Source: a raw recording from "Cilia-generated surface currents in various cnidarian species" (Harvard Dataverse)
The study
Live cnidarians of many groups (corals, anemones, corallimorpharians, zoanthids, octocorals, hydrozoans, scyphozoans, cubozoans, a staurozoan) were filmed after fluorescent beads were applied, to trace any water movement along the body surface. There are usually three specimens or colonies per species; no treatments or controls are recorded.

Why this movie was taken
It is one of three listed recordings of this gorgonian octocoral (branches bearing retractile eight-tentacled polyps) with 63-75 µm beads. Magnified colour video under red fluorescence lighting, single view. Beads are bright dots, clumps or clouds, and discs when out of focus; cilia are not labelled and no tissue stain is recorded. When beads were applied is not recorded. Excerpt chosen for a steady view: 300 frames, 0.1668 s apart (one in 5 kept), from 31.0 to 80.9 s of a 165 s video; dark margins cropped. Scale and orientation are unknown; glow enlarges beads. Beads can also move by sinking, leftover flow or the animal's movements, and can stick in mucus; whole-view shifts and focus or brightness changes may come from the camera or operator.

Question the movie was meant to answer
Do beads on or near the colony move, and if so where, in which direction and how fast, and does any movement follow the surface?

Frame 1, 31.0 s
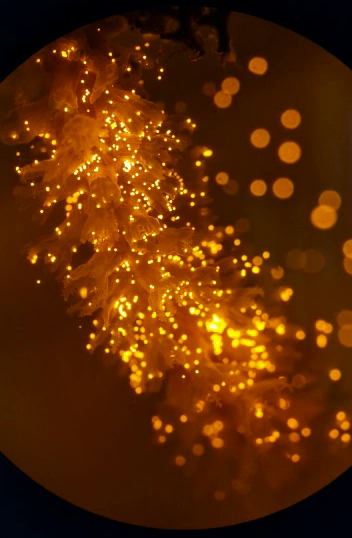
This gorgonian branch is a colony of small polyps, each a fleshy column crowned by eight side-branched tentacles and joined to its neighbours by shared tissue around a supporting axis. In octocorals generally, gastrovascular canals link the polyps, and a ciliated groove in the pharynx, the siphonoglyph, drives water inward. Muscles withdraw the polyps when they are disturbed, and mucus and tentacles trap particles. Whether the outer epidermis of this species also drives a surface current is what the beads test: ciliary transport should carry them along tissue in consistent directions, whereas sinking, leftover flow or polyp bending should move them in other ways.

At this moment many polyps are at least partly extended, since columns and ragged, lobed tentacle crowns stand out from the branch on both sides. Beads are scattered over columns and tentacles, sharp where the tissue is in focus, and gather into dense clumps farther along the branch, probably caught between polyps or in mucus. The large discs beside the colony are beads well out of the focal plane, either suspended in water or resting on another surface, so they may serve as a reference for flow away from the tissue. One frame cannot show whether any bead is moving or whether the cilia are active.

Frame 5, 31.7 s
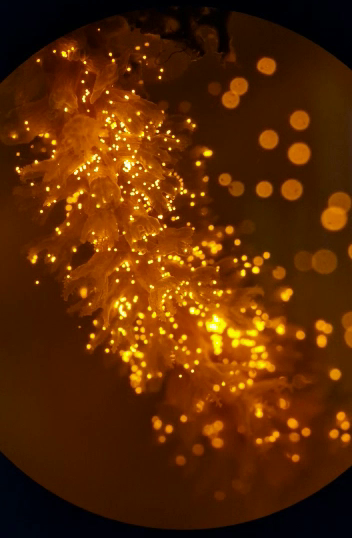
The water beside the colony is moving while the branch holds still. The out-of-focus beads glide steadily away from the branch, keeping nearly the same heading and covering nearly half a disc's width in 0.7 s, so they are carried by the water or float at its surface rather than resting on something, which settles the alternative left open earlier. Smaller, less defocused discs, including one near the polyps, move only about a third to two thirds as far. This probably reflects slower water nearer the colony's depth, as expected where flow is dragged by a solid body, although depth is only inferred from blur.

Polyps neither bend nor withdraw, and almost all beads on tentacles, columns and clumps keep their places, so most are probably held by mucus or lodged between tentacles. The exceptions are two sharp, free beads beside the lower polyps, which slip the other way by about one of their own widths or a little more; another off the far flank shifts slightly. A shared drift well off the tissue looks more like leftover flow than epidermal ciliary transport, but beads also move in focus beside the polyps, and stuck beads cannot show that cilia are inactive.

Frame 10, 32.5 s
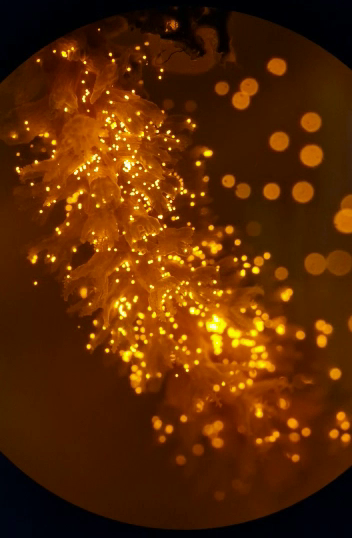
The polyps stay extended and still, while the water beside them keeps sliding away from the branch in layers. Beads of similar blur move together along nearly the same heading at a steady pace. The largest discs travel farthest, about half their width or more in 0.8 s, while smaller discs cover roughly a quarter to a half of their own width. Because blur predicts speed better than distance from the polyps, this supports shear between depths, with the fastest water well away from the focused tissue.

Two small, sharp beads beside the lower polyps go the other way, each covering one to two of its own widths, and another off the far flank creeps outward. These free beads may be in a slower return flow at the colony's depth, as leftover circulation in a dish can produce, although local ciliary pumping cannot be excluded, since the two beads are in focus with the tissue.

Beads on tentacles and columns, and in the dense clumps, still do not advance. Adhesion to mucus could be masking any transport there.

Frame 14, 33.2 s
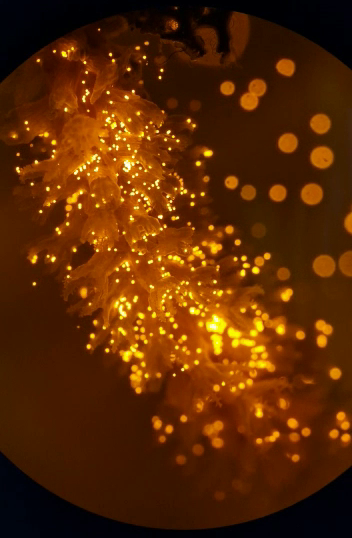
The water beside the colony keeps flowing outward in a steady, sheared layer while the extended polyps stay passive. The largest bead discs advance a little under half their width in 0.7 s, medium discs move less, and the least blurred moving ones barely advance. Travel falls roughly in step with blur, as a smooth speed gradient with depth would produce. The headings fan apart very slightly, which probably reflects the wider circulation.

Both sharp beads beside the lower polyps keep moving the opposite way, toward the neighbouring crown and the far flank. The faster covers about two of its widths per second, roughly half the speed of the fastest discs. The bead off the far flank again edges outward. This persistence fits a return flow near the colony's depth. Because the two beads pass close in front of the colony and roughly parallel to it, a weak local ciliary current also remains possible.

No tentacle or column visibly bends, and beads in the clumps stay put, so muscle activity is not driving this motion.

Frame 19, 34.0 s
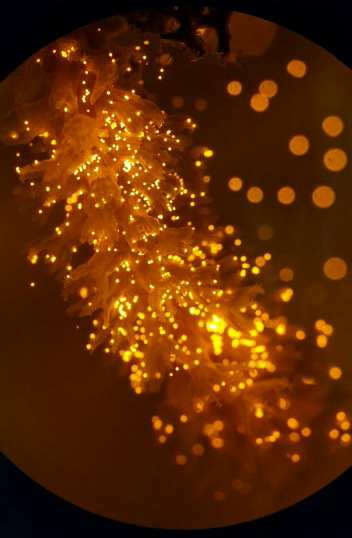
The water around the colony keeps shearing past polyps that remain extended and passive, with no sign of a pulse or change of pace. A very large, faint disc, probably a still more defocused bead, slides out from behind the dark object near the upper branch. It moves roughly twice as far as the other large discs, which extends the link between blur and speed. The object's sharp edge seems to cut across this disc, hinting that the fast layer lies behind the focused tissue.

Mildly blurred beads off the colony's lower flank barely move, while the two sharp beads beside the lower polyps still travel the opposite way, one nearly twice as fast as the other, and the one off the far flank creeps outward. Drift therefore appears to fall toward zero and reverse near the focal depth, as in a recirculating dish flow, although the stationary beads may simply be stuck to unseen tissue or mucus.

Beads on tentacles and columns still do not travel along the epidermis, so transport by cilia at the surface itself remains undetected rather than excluded.

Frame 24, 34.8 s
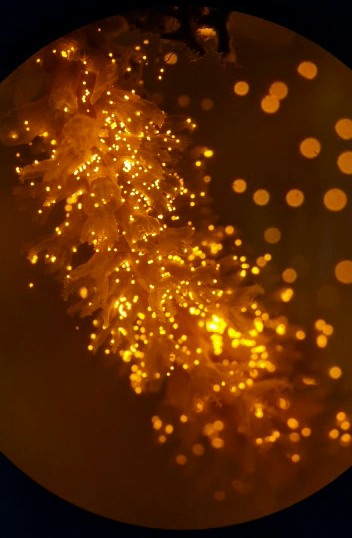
Water behind the colony keeps flowing outward past polyps that stay extended and passive. The largest clear discs again move about half their width in 0.8 s, while less blurred ones lag, with no pulse or change of pace.

The origin of this layer is now clearer. A faint bead appears at the polyps' upper edge, while dim discs beside the dark object and off the mid-branch brighten as they move outward. This is probably because the branch blocks less of their light. It supports a layer passing behind the tissue rather than being launched from visible polyp surfaces.

Near the focal depth, the two sharp beads beside the lower polyps still move the opposite way and draw up to the neighbouring tentacle crown, the nearer one slowing slightly; the bead off the far flank creeps outward. A bead at a lower-flank polyp edge may shift slightly toward the branch, hinting at local eddies or a tiny tentacle movement. Beads elsewhere on columns and tentacles stay put, so no bead attached to tissue reveals surface transport.

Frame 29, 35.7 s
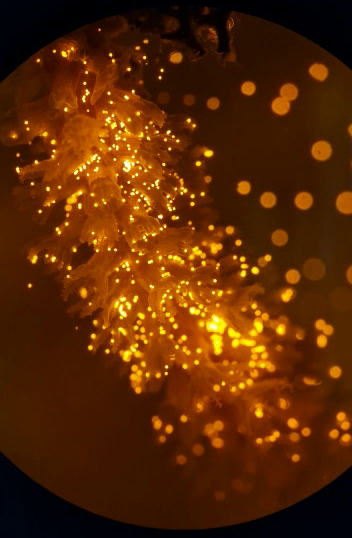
The water layer behind the colony keeps sliding outward at an even pace, and the polyps neither drive it nor respond to it visibly. Large, strongly defocused beads again advance about half their width in 0.8 s, while less blurred ones near the mid-branch cover roughly a quarter to a third. A broad, faint disc off the mid-branch brightens as it moves outward, and the dim row beside the upper polyps brightens too. The blurriest disc becomes clear only well away from tissue, as expected if the branch's shading spreads wider with depth, although uneven lighting could contribute.

The upper row drifts slightly toward the colony's upper end and beads farther out slightly toward its lower end, so the layer is spreading, probably as part of a wider circulation.

At the focal depth the opposite drift reaches a lower tentacle crown. One sharp bead begins to pass in front of it without slowing, while its neighbour slows further at the tentacle tips, as water close to a solid surface would. The far-flank bead keeps creeping outward. Tentacles hold their posture and attached beads stay put, so mucus could still hide ciliary beating at the surface.

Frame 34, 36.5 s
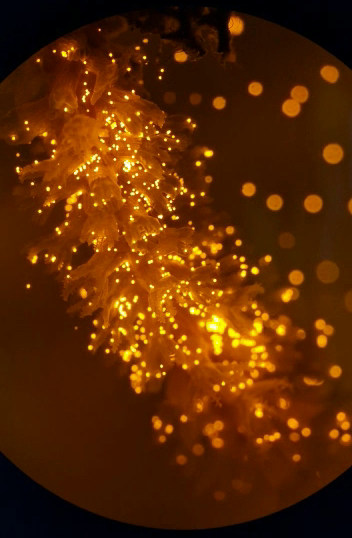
The water layer behind the colony keeps shearing outward at an even pace, and the polyps stay extended without driving or responding to it. The blurriest bead discs again advance about half their width in 0.8 s, while less blurred ones move a third or less. Another large bead slides out from behind the dark object near the upper branch and is cut cleanly by its edge, strengthening the case that this fast flow lies behind the structures in focus.

One mid-branch bead fades markedly as it moves outward, while a larger neighbour stays visible and the dim upper row barely brightens. That weakens the earlier idea that beads simply brighten as they clear the branch; patchy light, perhaps including shadows cast by the polyps, is a better explanation.

On the near side, a sharp bead glides across the face of a lower tentacle crown the opposite way, about two of its widths per second, without being caught. The bead off the far flank also creeps outward, consistent with a slower counterflow in front. Beads on tentacles and columns hold their places.

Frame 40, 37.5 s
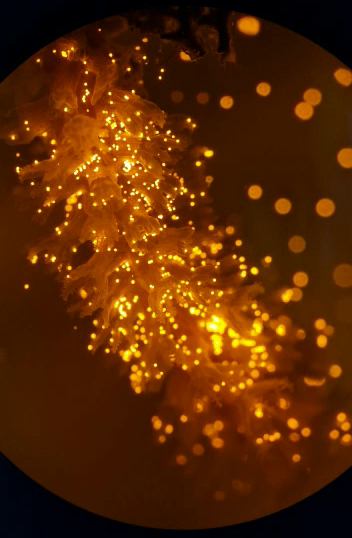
The water layer behind the colony keeps shearing outward at the same pace, and the extended polyps still take no visible part in it. The blurriest bead discs cover about two thirds of their width in 1.0 s, the same speed as before, while less blurred ones near the mid-branch lag. The bead that faded earlier brightens again as it moves on, as if crossing a shadow; this favours patchy light over any change in the bead or its depth.

Using a sharp bead as a rough ruler, the fast layer moves at a few tenths of a millimetre per second, the sharp bead crossing a lower crown about half as fast the opposite way, and the bead off the far flank only about an eighth as fast. Such speeds lie within or below ciliary currents measured close to black-coral tissue, about 0.3 mm/s on average (PMC13319206), so speed alone cannot identify the driver. The pattern is more telling: motion is strongest far from the focused tissue, while beads on tentacles and columns hold their places. That argues against cilia driving the deep layer, but not against their helping the slower drift over the crowns.

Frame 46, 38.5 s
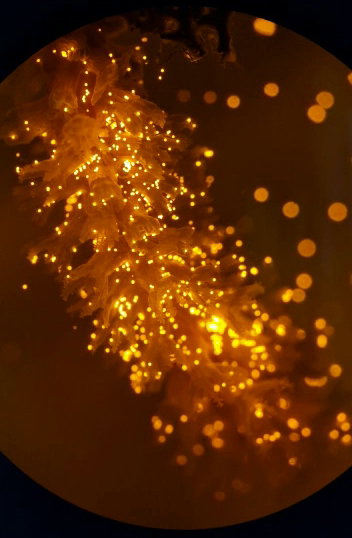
The water layer behind the colony keeps shearing outward at an even pace, while the polyps stay extended and passive. The blurriest clear beads again cover about two thirds of their width in 1.0 s. A very faint, broad disc off the far flank seems to edge toward the branch in the same direction. If it is a bead, the layer enters on one side, passes behind and leaves on the other, which would argue against the near polyps as its source.

Two details support this geometry. A bead beside the dark object breaks into fragments as it moves behind the ragged edge. Off the mid-branch, one faint disc dims while the bead ahead of it brightens, as expected for beads crossing a fixed shadow.

In front, the sharp bead keeps gliding across the lower crown toward the far flank. Its slower companion lingers at the crown's tentacle tips, where a more blurred bead beside it turns mottled, probably seen behind a tentacle. Beads attached to columns and tentacles hold their places, so no transport shows in them.

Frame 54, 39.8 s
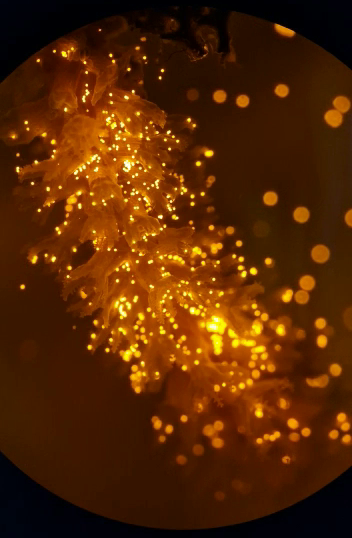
The water layer behind the colony now shows up on both sides, which makes it a through-flow rather than something the visible polyps launch. The faint, broad disc off the far flank moves nearly its own width toward the branch in 1.3 s, confirming the tentative movement noted earlier; it is very probably a deep bead. An equally faint disc leaving the opposite side covers nearly as much. Beads entering and leaving at similar speeds suggest that the colony adds little to this layer, although their depths may differ.

The second bead in the upper row brightens while the one behind it stays dim, as expected if they cross the same fixed shadow edge in turn.

In front, the counterflow continues: the sharp bead finishes crossing the lower crown, passing in front of a bead held there, while its companion hardly advances beside the tentacle tips and the far-flank bead creeps outward. A free bead slides over polyps that keep hold of others, so the attached beads, which stay still, say little about water or cilia just above them.

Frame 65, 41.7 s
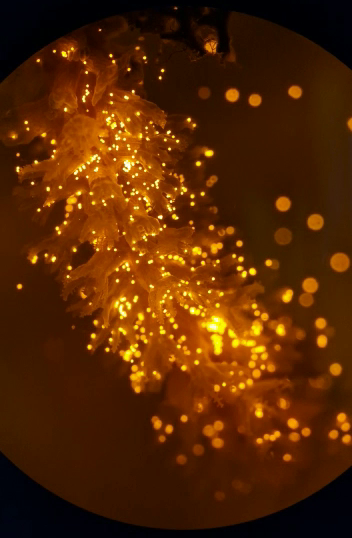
The through-flow behind the colony keeps its heading and roughly its earlier pace, while the polyps stay extended and passive. Over 1.9 s, the blurriest beads travel a little more than their own width and medium ones about one width. Two less defocused beads lower down cover only a quarter to a half, so the shear persists.

The faint bead off the mid-branch brightens several-fold without slowing, while another nearer the lower polyps fades as it drifts, as expected for beads crossing patchy shadow. Beside the mid-branch, a dim disc slides out from behind a sharper bead that barely moves, evidence that fast and slow beads lie at different depths.

In front, the sharp bead leaves the lower crown and skims the bead clump at the next tentacles, covering three to four of its widths toward the colony's upper end and the far flank. Its companion beside the crown has almost stopped, and the far-flank bead still creeps outward. So the counterflow in front continues, slower where it touches tentacles. Beads on columns and tentacles hold their places.

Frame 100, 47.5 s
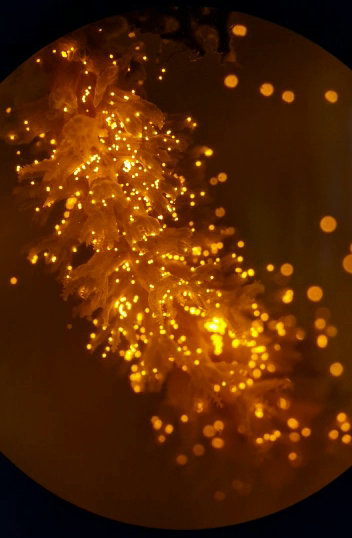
The through-flow behind the colony continues without a pulse, but nearer the polyps it slows and turns. Over 5.8 s the large mid-branch discs travel nearly three of their widths, whereas a less blurred one farther down shifts under one, mostly toward the colony's lower end, and a sharper bead beside the mid-branch creeps that way. Beads of the upper row move a little more slowly than before. Two overlapping beads near the upper flank separate as they drift outward at different speeds. Such bending and shearing fits wider circulation around an obstacle, although weak ciliary drive cannot be excluded.

In front, the sharp free bead skims the lower polyps' tentacle tips for about nine of its widths, roughly along the flank toward the upper end, still in sharp focus. The far-flank bead starts to turn, moving toward the upper end as much as outward, and blurs, so it is probably changing depth. Polyps stay extended and most beads on them hold, but a crown beside the dense clump slowly spreads over some of the beads there, a gentle muscular or hydrostatic change of posture.

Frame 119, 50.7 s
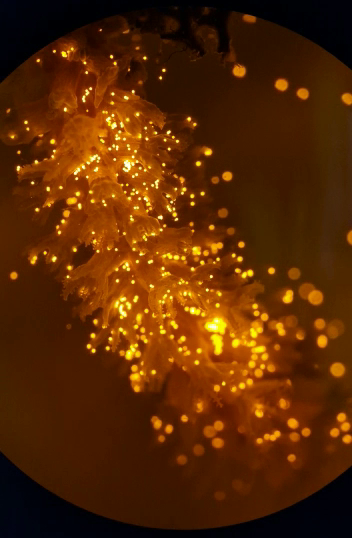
The water layer behind the colony is still flowing without a pulse, but it now spreads strongly instead of sliding off on one heading. Over 3.2 s the upper beads beside the dark object climb steeply toward the colony's upper end, the next ones drift mainly outward, and the large mid-branch disc heads outward and toward the lower end, covering about one and a half widths. The upper beads now move at about two thirds of their pace at 41.7 s. The fan probably reflects water turning within a wider circulation; the slowing could be partial decay of leftover flow, or entry into slower water.

The far-flank bead no longer creeps outward; it moves toward the colony's upper end, roughly parallel to the branch but clear of the tentacles, and is more blurred, probably deeper. The sharp bead that skimmed the lower polyps continues the same way along their tips, slowing as it reaches an outer one. Two beads following the flank could be in a turning eddy or a weak ciliary current, and cannot separate them.

Near the lower mid-branch, deep discs slip past slower, sharper beads, so shear persists. The polyps stay extended, and their attached beads show no epidermal transport.

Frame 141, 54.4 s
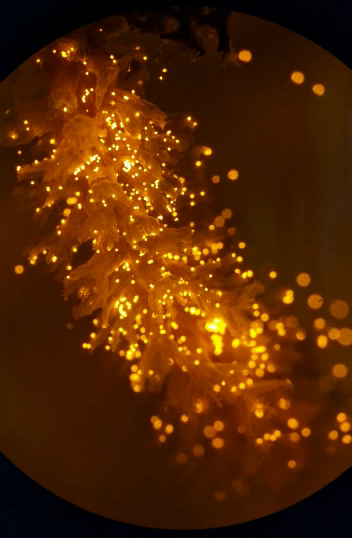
The flow behind the colony fans out and now holds its pace. Upper beads beside the dark object travel about one and a half of their widths in 3.7 s, the same speed as over the previous three seconds. The nearest climbs mostly toward the colony's upper end and its neighbours mainly outward, while mid-branch discs still drift outward and toward the lower end.

The bead off the far flank now curves back toward the branch while continuing toward the upper end, growing more blurred as it goes. Having earlier crept outward in sharp focus, it has turned through much of a loop and probably sunk behind the focal plane, so water from the near side may be joining the layer behind. Along the mid-branch, a dim disc emerges from behind the polyps, again placing moving water there.

The free bead that skimmed the lower polyps passes an outer tip slowly and comes out beyond it. Higher on that flank, a fine thread, probably mucus, stretches between a tentacle and a bead on the neighbouring polyp, and beads strung along that polyp's edge have slipped slightly. Polyps stay extended, and most other attached beads remain in place.

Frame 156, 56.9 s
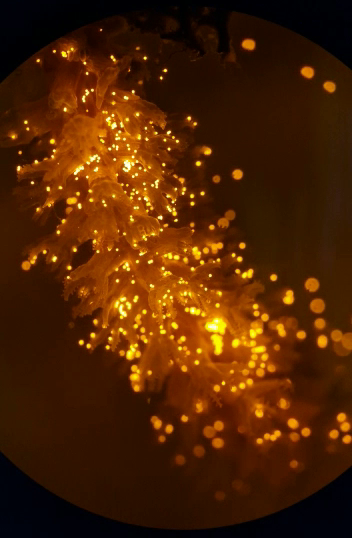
The water is still circulating around the branch at an unchanged pace. Upper beads beside the dark object cover nearly one of their widths in 2.5 s, as fast as before, so there is no sign of decay over this stretch. They still fan out, the nearest climbing toward the colony's upper end and the others mainly outward.

Off the far flank, the looping bead moves almost its own width toward the branch and now lies close to the tentacle tips, but it is far more blurred than the beads held there, so it is probably deeper than they are. Lower on that flank, the free bead that arrived along the polyp tips draws clear of them and drifts outward, beginning to lose focus. Inflow at one level with outflow lower down fits a slow eddy wrapping from the colony's near side to its back, although local ciliary pumping could produce a similar loop.

The polyps remain extended, with no visible capture stroke toward the arriving bead. Most beads on tentacles and columns stay put.

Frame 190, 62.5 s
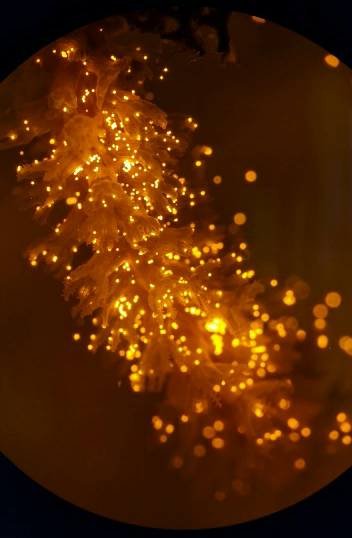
The circulation around the branch keeps bringing water in at one flank and carrying it away beyond the other, and the looping bead now slips behind a polyp. As it reaches the tentacle tips it breaks into fragments and crescents, reappears piecemeal between neighbouring tentacles, and then disappears behind them, still moving inward. The beads left at the tips were there before it came. No tentacle visibly curls toward it, so the polyp neither catches the bead nor responds, and near-side water that turned at the flank has probably joined the layer behind. Lower on that flank, the free bead still drifts outward and begins to turn toward the upper end.

Behind the colony, the upper beads travel about two widths in 5.6 s, still fanning apart and showing no decay. That weakens fading leftover flow, but does not identify the driver. Near the lower mid-branch, a deep disc slides past a much slower neighbour, so shear persists. Most attached beads hold their places, but along one far-flank polyp, beads near the mucus-like thread slip behind its edge, perhaps as the polyp shifts.

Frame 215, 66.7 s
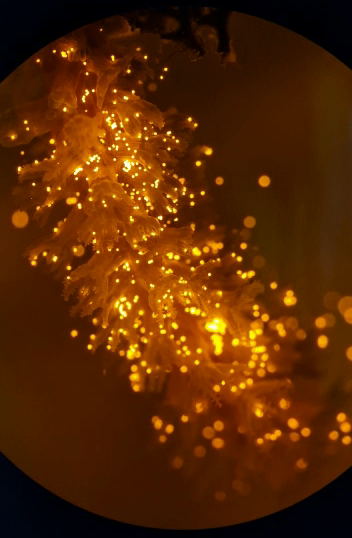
Water is still being carried behind the branch, with the inflow now much clearer. A large, strongly defocused bead enters off the far flank and covers nearly its own width toward the polyps in the last 1.3 s. Another disc slides into a dark gap between polyps that was empty before, a bead passing behind the colony and seen through the gap. It is very probably the looping bead, because it comes from behind the same polyp, at a matching pace, and is slightly more blurred. If so, a bead has gone from in front of the focal tissue, round the flank, to behind it.

The entering bead moves about three times faster than the upper beads leaving opposite, which advance just over one width in 4.2 s. The larger disc may simply lie in a deeper, faster layer, or water may slow in the colony's wake. The upper beads also now veer slightly toward the colony's lower end, so the circulation is still turning.

Along the lower flank, a fine, sharp fleck drifts just off the polyps toward the upper end, following the path of the earlier free bead. One upper tentacle tip may shift slightly, but the polyps stay extended.

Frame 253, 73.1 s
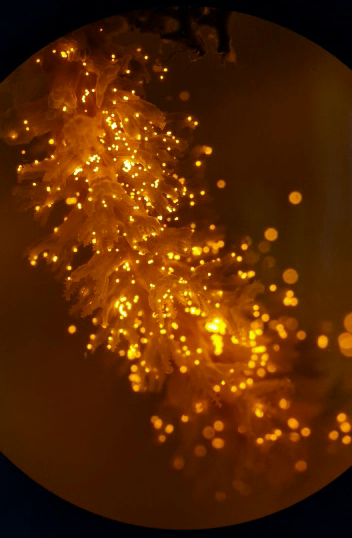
Water keeps passing behind the branch, and one bead now shows this directly. The large disc that entered off the far flank advances steadily at about two thirds of its width per second, breaks up behind tentacle edges, reappears whole in the gap between polyps, then vanishes behind tissue. The disc in the next gap, probably the looping bead, also passes out of sight, still moving inward. On the opposite side, a bead first shows as fragments, then a crescent, then a bright disc as it clears probably shaded tentacles.

The upper outgoing bead covers about two and a half widths in 6.4 s, clearly faster than before, still veering toward the colony's lower end. It and its neighbour speed up a little with distance from the branch, supporting slow water in the colony's wake and arguing against continued fading of the flow.

Off the lower flank, the fine fleck keeps drifting past the tentacle tips toward the upper end, at roughly a third of the entering disc's speed, while the free bead ahead of it barely moves outward and turns the same way. Near-side water thus follows the flank without touching it. Polyps stay extended without contracting, and most beads attached to them hold still, though adhesion could mask ciliary beating.

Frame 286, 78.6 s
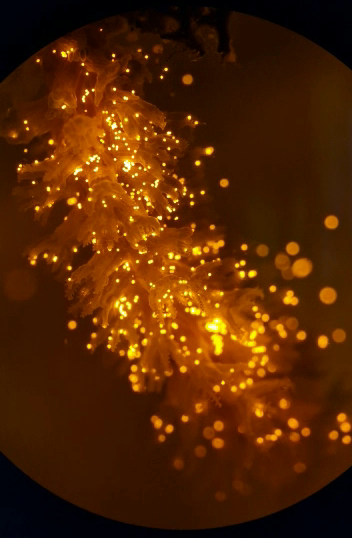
One polyp beside the lower mid-branch twitches while the circulation carries on around it. At about 74.5 s, within roughly half a second, a tentacle flattens and the beads on it and its neighbours jump together, one by several bead widths, before settling into a new arrangement. Only muscle moves tissue this fast. No crown withdraws, and the passing deep beads do not change pace, so the twitch does not drive the flow; what triggered it is not shown.

The water still speeds up as it leaves. The upper outgoing bead advances about three of its widths in 5.5 s, faster than before, whereas a similarly blurred bead nearer the polyps manages under two; this favours slow water in the colony's wake. A large, deep bead brightens as it emerges from beside the polyps and overtakes two smaller, slower discs, so shear and patchy shadow both persist. Toward the colony's upper end, beads still climb steeply, and a new faint, broad disc enters off the far flank.

Lower on that flank, the free bead now shifts about half its width toward the upper end and grows more blurred, repeating the turn of the earlier looping bead. That suggests a persistent eddy, though its driver remains unresolved.

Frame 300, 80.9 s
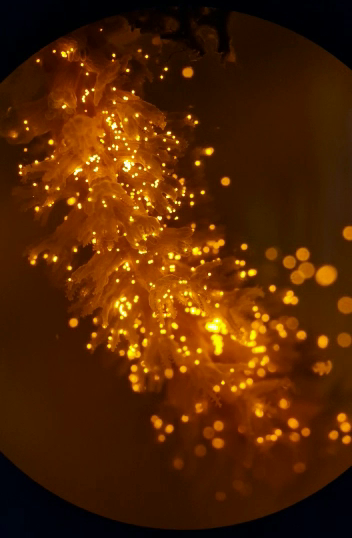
The circulation keeps carrying water behind the branch, and its layers now slide past each other in a single group of beads. A faint, large disc that seemed to be one blurred bead separates from a smaller disc it overlapped, travelling over one of its widths in 2.3 s while the smaller ones lag at about half that speed. A bright deep bead keeps pace with it, whereas a sharper bead farther toward the lower end does not advance. Beside that one, a deep bead probably comes into view as ragged fragments, lit or screened through tentacle edges, again placing the flow behind polyps.

The faint disc off the far flank moves in and fades near the tentacles. Lower down, the free bead edges slightly toward the upper end, weakly supporting the eddy's turn.

One far-flank tentacle tip flicks at about 80 s, shifting its beads together within about 0.3 s, a small muscular flexion; no polyp withdraws. Over the excerpt, the beads trace water moving past and around the colony: fast behind it, and slower the opposite way across the near crowns and along the far flank. What drives this, and whether mucus hides ciliary beating, remains unresolved.

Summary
This gorgonian colony holds extended, eight-tentacled polyps in water that moves around them. From 31.0 s, deep beads slide outward behind the branch at roughly a few tenths of a millimetre per second, and less blurred beads lag, so the flow is layered by depth. Beads enter off the far flank (38.5-39.8 s), and some pass behind the tissue (66.7-73.1 s), so the visible polyps do not launch this layer. The flow fans out by 50.7 s. Upper beads slow by nearly half between the first seconds and 50.7 s, then hold pace; the deepest beads show little slowing, and later outgoing beads speed up away from the branch (66.7-78.6 s), probably leaving its wake.

On the near side, water moves the other way. A sharp bead crosses a lower crown and skims the tentacle tips toward the far flank at about half the deep speed (31.0-47.5 s), then drifts outward and turns (54.4-78.6 s). An earlier bead makes the same turn (47.5-54.4 s), blurs, slips behind the tentacle tips (56.9-62.5 s), and very probably reappears deeper in a gap between polyps (66.7 s).

No polyp withdraws. One twitches at about 74.5 s, a tentacle tip flicks at about 80 s, and a few crowns change posture slowly. Most tissue-borne beads stay put, probably held by mucus or between tentacles.

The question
Partly answered. Beads clearly move near the colony: fast behind it toward one side (31.0-80.9 s), and more slowly the opposite way in front (31.0-47.5 s), turning at the far flank. Speed varies with depth and place. Some movement does run parallel to the colony: the near-side bead passes over crowns and along the tips, and a fine fleck follows the lower flank (62.5-80.9 s). Both stay free, so they may ride the wider circulation or a weak ciliary current. Beads held on columns and tentacles show no common direction. The driver remains unresolved: partial slowing followed by persistence fits neither simple decay nor a clear ciliary source. Free beads also stream past the branches in recordings of two other colonies. Adhesion may hide ciliary beating, and speeds are approximate without a scale.

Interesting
1. Polyps stay extended while carrying many beads, and no capture stroke is visible as a bead passes close behind tentacle tips (56.9-62.5 s). They may ignore inert particles, habituate, or never be touched. The lack of withdrawal is clear, but the cause is unknown. Beads coated with prey extract could be compared with plain beads on freshly extended polyps.

2. Dense bead clumps persist from 31.0 to 80.9 s, although beads strung along one far-flank polyp slip behind its edge near a fine, probably mucous thread (50.7-62.5 s). Clearing may be slow, by mucus shedding or small polyp movements. Persistence is well supported; true loss is uncertain. Long time-lapse with stained mucus and ciliary imaging would test this.

3. Water crossing the near crowns seems to turn at the far flank and return behind the branch, so particles could pass polyps twice. The turn is clear for one bead and partial for a second; the link behind the tissue is very probable, and any feeding benefit is untested. Depth-resolved tracking could compare live colonies, cilia-inhibited colonies and inert casts in still and controlled flow.

